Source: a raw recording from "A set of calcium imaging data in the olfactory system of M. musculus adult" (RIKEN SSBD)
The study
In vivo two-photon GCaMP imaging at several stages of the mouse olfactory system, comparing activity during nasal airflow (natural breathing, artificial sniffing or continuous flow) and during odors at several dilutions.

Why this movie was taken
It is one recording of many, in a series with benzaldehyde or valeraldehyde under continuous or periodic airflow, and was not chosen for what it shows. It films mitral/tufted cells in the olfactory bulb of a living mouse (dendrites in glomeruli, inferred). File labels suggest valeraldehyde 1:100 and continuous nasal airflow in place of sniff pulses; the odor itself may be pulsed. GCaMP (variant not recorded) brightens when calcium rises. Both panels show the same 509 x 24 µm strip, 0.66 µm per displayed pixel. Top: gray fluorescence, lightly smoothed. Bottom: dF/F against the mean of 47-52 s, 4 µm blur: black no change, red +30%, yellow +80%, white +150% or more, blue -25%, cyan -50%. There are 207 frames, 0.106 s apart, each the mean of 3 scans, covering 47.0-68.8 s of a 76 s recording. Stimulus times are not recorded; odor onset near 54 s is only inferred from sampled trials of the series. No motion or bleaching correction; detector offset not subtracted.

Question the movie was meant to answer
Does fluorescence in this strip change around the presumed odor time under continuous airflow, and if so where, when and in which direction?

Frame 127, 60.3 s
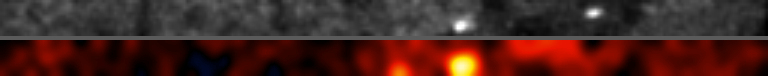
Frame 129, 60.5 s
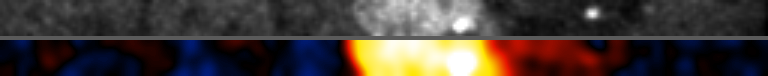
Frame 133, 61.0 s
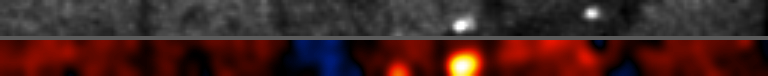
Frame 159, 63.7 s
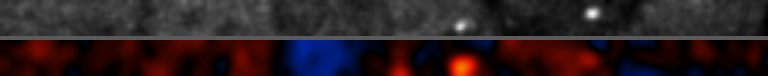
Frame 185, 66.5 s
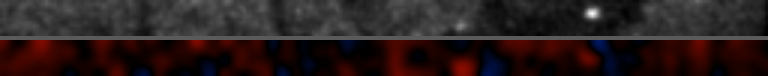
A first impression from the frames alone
Weakly driven glomerulus stays suppressed for about 4 s after bursting stops, while its strongly driven neighbour does not. Seen: calcium in the adjoining tufts is about 20% below baseline at 61.2 s, about 10% below near 64 s, and at baseline by about 65.5 s. The suppressed zone has sharp edges and fills this patch only. The first glomerulus fired far more strongly, yet is at or slightly above baseline for most of this time. The patch's peaks shrank and its troughs deepened during the bursts, so the suppression was building before the odor presumably ended. Inference: this is not a simple after-effect of the tufts' own calcium load. Slow GABAergic inhibition, or adapted sensory axons that lose their tonic airflow drive, could cause it. The notes do not separate these.

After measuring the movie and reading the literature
One odor patch goes quiet after odor ends
In 6 of 6 recordings of one strip of mouse olfactory bulb, a small patch of output-cell branches dipped below its resting calcium level for seconds after odor, while its neighbor dipped after benzaldehyde (2 of 2) but not after valeraldehyde (0 of 4); the cause was not tested.

Mitral and tufted cells gather in glomeruli, each fed by one kind of sensory neuron. The reader saw one patch fall below resting calcium after a valeraldehyde train while its harder-driven neighbor did not. Seen: this is real. In movie 116 the patch averages -28% over 61.2-64.2 s, outside every pre-odor window of that length, with 20 of 28 frames below the lowest pre-odor frame. It fills a sharply bounded zone of about 48 µm and recovers by about 65.3 s. Shift correction does not change it; detector offset changes the size but not the sign.

The trough is present in 6 of 6 movies of this strip. The contrast with a strongly excited neighbor that does not dip is narrower, 2 of 6: under periodic valeraldehyde the neighbor's mean is little changed (2 movies), and after benzaldehyde it falls to about -0.45 (2 movies). Recovery within about 4 s also holds in only 2 of 6.

Untested: the cause. Axons, glutamate, inhibition, valve times, no-odor trials and depth movement could not be examined. The reader inferred that this is no simple after-effect of the patch's own calcium load. Between places that stands: of 18 region-movies with clear early excitation, 10 dip and 8 do not, and neither response size nor adaptation sorts them. Within the patch, benzaldehyde drives more and leaves a deeper trough than valeraldehyde, which suggests an own-response after-effect. But across the four valeraldehyde movies the absolute fall is the same despite different early responses, so there is no graded relation there.

The reader's two proposals are slow inhibition and lost airflow drive. Inhibition from this one neighbor is weak, because the patch falls as much when the neighbor is barely excited; other sources remain open. Airflow loss is weak, because under periodic flow the neighbor follows each sniff and the patch hardly does, yet the patch dips.

I favor, at about 50%, a glomerulus- and odor-specific loss of resting drive. Published work pulls both ways: suppression of mitral/tufted cells is nearly always shared by glutamate input (PMC8059884), yet complex output dynamics were not seen in input axons (PMC8474650).

The likely source, Iwata, Kiyonari and Imai 2017, was not accessible; its Figure 8 or S8 may plot these traces. The nearest paper opened is PMC8474650. What is left as new is modest: one neighbor that undershoots after one odor and not another, on one strip and probably one animal.

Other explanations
1. Slow lateral inhibition onto the patch (about 20%). For G1 as its source: adjacent, and the patch follows G1 by about 0.2 s in valeraldehyde (with a 0.63 s period, leading by 0.42 s is equally allowed). Against G1: in periodic valeraldehyde its mean barely rises (+0.05 to +0.09) and in benzaldehyde it is near -0.2 by the end of the train, yet the patch falls as much or more in absolute units. Other glomeruli, including ones outside the strip or the active dark-gap region, are not excluded.

2. Loss of tonic airflow drive (about 10%). Against: under periodic airflow G1 follows sniffs (CV 0.34-0.35) and the patch hardly does (0.07-0.10), yet the patch dips and G1 does not. A sniff-free tonic drive, or spontaneous receptor firing, is not excluded.

3. Intrinsic after-hyperpolarization (about 10%). For: deeper with the stronger odor. Against: G1, driven harder in 116 and 117, shows none; recovery takes seconds (established knowledge: long for it).

4. Focus, motion, bleaching, blood flow or display (about 5%). Shift correction leaves all six values within 0.01-0.02, but depth focus and blood flow cannot be tested. Benzaldehyde trials move 2-3 µm. Opposite-sign neighbors and recovery argue against. Texture after odor is below the split-half baseline (0.87-0.93 against 0.99-1.00), so some change in what is in view, or uneven cell responses, remains.

5. G1 at its floor. Not supported: G1 falls to about -0.45 after benzaldehyde.

6. G1's dip hidden by bright cells. Mostly excluded: without spots only about -0.1 for half a second. A smaller hidden dip under a general post-odor rise remains possible.

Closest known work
Nearest: PMC8474650 (opened, passages). Of 500 mitral/tufted glomerular measurements, 62 had complex dynamics not seen in the input, including off responses, polarity changes and off-activity followed by suppression (2/500). Same: diverse glomerulus-specific output dynamics with suppression. Differs: an excitatory train followed by a pure seconds-long trough is not described in the passages read. It also speaks against a purely sensory-axon origin, since the complex responses were not seen in the input.

PMC8059884 (opened, passages): adapting and suppressive responses, suppression shared by glutamate input. Differs: suppression scored only to 0.5 s after odor offset.

PMC11908152 (opened, passages): excited and suppressed glomeruli, benzaldehyde among the odors. Differs: measured during odor.

PMC13116878 (opened, passages): glomeruli differ in resting activity, from sensory firing, airflow and cholinergic input. Differs: no post-odor trough in the passages read.

PMC3578271 (opened, passages): OFF and inhibited juxtaglomerular neurons. Differs: different cells.

PMC7335155, PMC8127944, PMC3610170, PMC4219419, PMC8369031 were opened in passages; no matching contrast found.

Left as new: the same neighbor undershoots after one odor (2 of 2) and not the other (0 of 4), beside a patch that undershoots after both (6 of 6).

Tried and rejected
Could the processing have made it? Averaging 3 scans cannot create a dip lasting seconds. The excerpt shows only 47-68.8 s of 76 s, so full recovery is unseen in four movies. Display scaling and unsubtracted offset change the size, not the sign. Gamma was inverted from the stated 0.8; the black level is unknown. Smoothing (4 µm) is far below the 48 µm zone. A single plane is shown, so depth movement is untested.

Rejected or weakened: lateral motion (shift correction), clipping, a global dip (left regions rise in 6 of 6), a floor in G1 and bright-spot masking, G1 as sole inhibitor, sniff-locked drive.

My own earlier claim narrowed: trough depth tracking the patch's response is supported only between the two odors, not within valeraldehyde in absolute units.

